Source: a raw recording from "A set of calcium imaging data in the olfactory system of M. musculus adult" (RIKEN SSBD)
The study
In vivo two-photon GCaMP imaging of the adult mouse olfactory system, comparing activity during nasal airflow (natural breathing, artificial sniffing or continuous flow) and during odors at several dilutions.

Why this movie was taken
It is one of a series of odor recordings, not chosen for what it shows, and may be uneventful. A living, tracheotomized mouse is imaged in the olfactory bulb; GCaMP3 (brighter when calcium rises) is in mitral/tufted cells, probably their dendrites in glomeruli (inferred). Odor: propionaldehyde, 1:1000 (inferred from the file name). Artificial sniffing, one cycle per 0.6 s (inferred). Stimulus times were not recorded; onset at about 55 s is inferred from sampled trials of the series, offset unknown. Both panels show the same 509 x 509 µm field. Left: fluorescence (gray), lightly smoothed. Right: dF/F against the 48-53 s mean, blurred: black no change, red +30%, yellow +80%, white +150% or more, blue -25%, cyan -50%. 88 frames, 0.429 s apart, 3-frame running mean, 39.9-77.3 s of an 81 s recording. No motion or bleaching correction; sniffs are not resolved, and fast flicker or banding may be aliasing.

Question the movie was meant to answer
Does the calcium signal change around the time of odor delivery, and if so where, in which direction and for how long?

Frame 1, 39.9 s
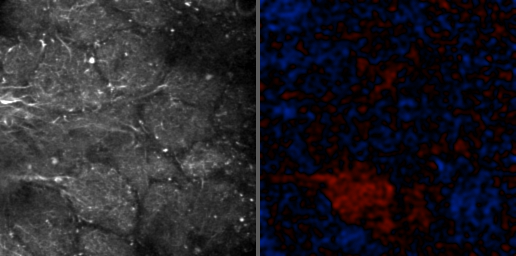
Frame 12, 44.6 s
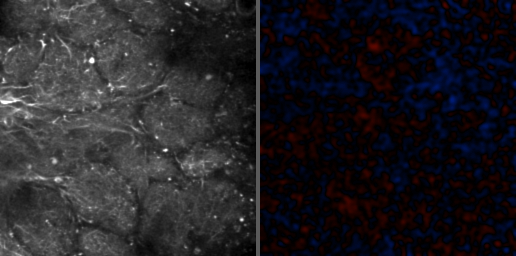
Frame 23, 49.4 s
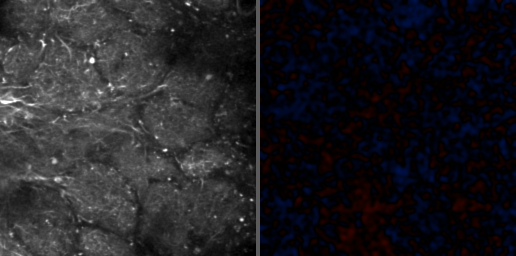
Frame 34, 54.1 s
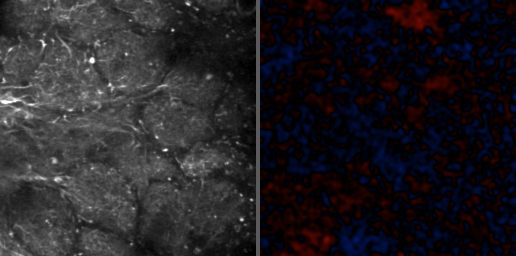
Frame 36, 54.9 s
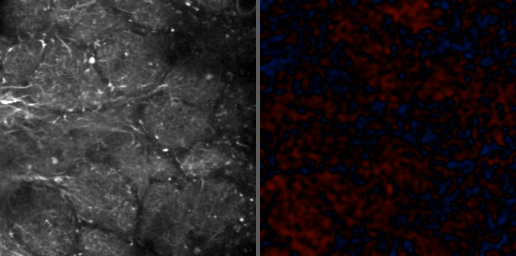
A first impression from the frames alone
A push-pull motif between neighbouring glomeruli recurs before the odor and partly at odor onset. At 39.9 s and again at 53.7 s the lower-central module is raised while the lower-edge module and the right member of the lower-right pair are lowered. A weaker version appears at 42.9 s: lower-central faintly up, lower-edge down. At 55.4 s the lower-central module is excited again and the right member dips briefly before its late rise at 56.2 s. The lower-edge module later stays suppressed during the odor. The same opponent partners therefore appear in spontaneous and evoked activity. This could reflect fixed interglomerular inhibition (short-axon or periglomerular cells) that also delays the right member. The shared pattern is seen in the frames; the wiring is inference. Each pre-odor change is only about 4-10%, with few instances.

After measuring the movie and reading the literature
Apparent glomerular push-pull is largely aliased sniffing
Opposite brightness changes in three smell-processing units of one mouse look like one inhibiting the others, but much of the pattern is each unit following a different moment of the artificial sniff, recorded too slowly to show the sniffs; slower drifts account for much of the rest.

What could not be tested comes first: there is no sniff trace, no fast recording of this field, no airflow-off control and no drug, so the sniff timing is inferred and the circuit untested. The sniff also fails to explain part of the observation.

In one field of mitral/tufted dendrites, the first reader saw glomerulus LC brighten while LE and RM dimmed. All three do so in 2 of 4 named frames (39.9 and 53.6 s); the other two show one pair each. As events this is no commoner than chance (3 of 12 LC-high frames, 2.1 expected) and is absent from both repeat trials. Beneath slow drifts, however, LC and RM are opposed in 3 of 3 trials (r -0.53 to -0.76), LC and LE more weakly (-0.31 to -0.48).

Most of that fast opposition is the artificial sniff. A 0.6 s cycle sampled every 0.43 s folds to 0.66 Hz, and 9 of 14 glomeruli in each trial peak there. Phase relative to LC repeats within 25 degrees in 11 of 13 others; LE and RM lie near half a cycle away, as do BR and FB, while LM and MS share LC's phase. Removing that one frequency weakens or abolishes the opposition in 5 of 6 pair-trials; removing five control frequencies does not. The processing contributes: slow sampling makes the beat, the running mean passes a fifth of it, and the edge-padded first frame is damped less. In trial 7 the sniff predicts frame 1 as +8.4, -4.4, -4.8% against +11.1, -4.6, -9.4% observed.

Against this reading: at 53.6 s the sniff gives under half of LC's change and a quarter or less of LE's and RM's. LE is mainly slow drift (76-84% of variance). In trial 7, LC-LE -0.58 and LC-RM -0.32 survive both corrections, though not in trials 8 and 9. Cross-trial prediction of frame 1 is modest (15 of 18 signs, r 0.37). RM's estimated dip before its late rise (3 of 3 trials) exceeds the sniff prediction, but filter ringing is not excluded.

Fixed inhibition from LC is not supported: phase does not predict odor response (Spearman -0.04), MS is in phase and suppressed, FB in antiphase and excited. Inhibition may still help set each phase.

Diverging sniff-locked timing of bulb output is known (PMC7378796; PMC6597857). The likely source, Iwata et al. 2017, concerns phase coding by its title; I could not read it. What is left is a caution for these three movies: small pre-odor fluctuations mix an aliased sniff with slow drift.

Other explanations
- Fixed inhibition LC -> LE/RM (reader), about 0.1 for some contribution beyond setting sniff phase. For: residual opposition in trial 7 (-0.58, -0.32), not in trials 8 or 9 (-0.05/+0.61, +0.11/-0.13). Against: with only the sniff line removed, r is 0.02/0.32/0.75 (LE) and 0.24/0.43/0.60 (RM) (trial 9 shift test p = 1.00). BR and FB are also near antiphase to LC yet excited early; MS is in phase yet suppressed; phase does not predict odor response (Spearman -0.04, p = 0.90) or frame-37 response (-0.41, p = 0.16; 13 ROIs). RM is 224 um from LC with in-phase LM between. Inhibition could still set the sniff phases; not testable here.
- Slow spontaneous drift plus coincidence, about 0.4 as main cause of frame 33 and much of LE: slow share of LE 76-84%; coincidence count at chance.
- XY motion: at most 0.2 px; phase map follows glomerular borders; static spot and dark area only 0.8-2.2%. A septum ROI shows 5%, in phase with LC, probably blur. Axial motion untested; about 0.05.
- RM dip at odor onset as true early inhibition: estimated -13, -11, -8% in 3 of 3 trials, 2-3 pre-odor SDs, against sniff-line prediction +7, +6, -2%. This goes against a sniff-only account. But the inverse filter can ring beside a steep rise; about 0.5 real. LC is only about +1% in that frame of trial 9.

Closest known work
Nearest opened: PMC7378796 (passages). Same: baseline sniff-locking of OSN glomeruli and of mitral/tufted cells in GCaMP6f, with timing diverging between mitral and tufted cells. Differs: sniff-resolved, natural breathing, OSN glomeruli or single output cells, not mitral/tufted glomerular averages in an undersampled movie.
PMC6597857 (passages). Same: artificial inhalation, two-photon; phasic excitation or suppression to clean air in some cells. Differs: 0.25 Hz inhalation, single cells, clean-air responses rare.
PMC8578712 (passages). Same: inhalation-linked temporal diversity across glomeruli. Differs: glutamate reporter, with odor.
Not opened: Iwata et al. 2017 (no PMC id found; likely source); PMC13116878 (glomerulus-specific basal activity partly driven by airflow); PMC6565375, PMC11908152 (interglomerular inhibition).
Left as new: only that this 2.3 Hz series carries an aliased, repeatable sniff-phase map for one field; a technical point.

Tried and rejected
- Correction to my first draft: I wrote '10 of 14' ROIs peak at the sniff line; the recount is 9 of 14 per trial. I also wrote that no opposition remains once the sniff line is removed; with slow drift removed too, trial 7 keeps some.
- Drift: at most 0.2 px.
- Circular-shift test of residual LC-LE, LC-RM: p for negative r 0.59-0.97 (trials 7, 8) and 1.00 (trial 9). Slow drift dominates these residuals, so this test is weak.
- Control periods: no stable phases; off-line map mean amplitude is 3.4-3.6% against 4.6-5.1% on the line, so many single pixels are noise-level.
- Sniff phase as predictor of odor response: not significant.
- Ridge inversion of the running mean: approximate only, because gain is low near the alias.
- First attempt at the added tests failed on syntax; rerun as a check.

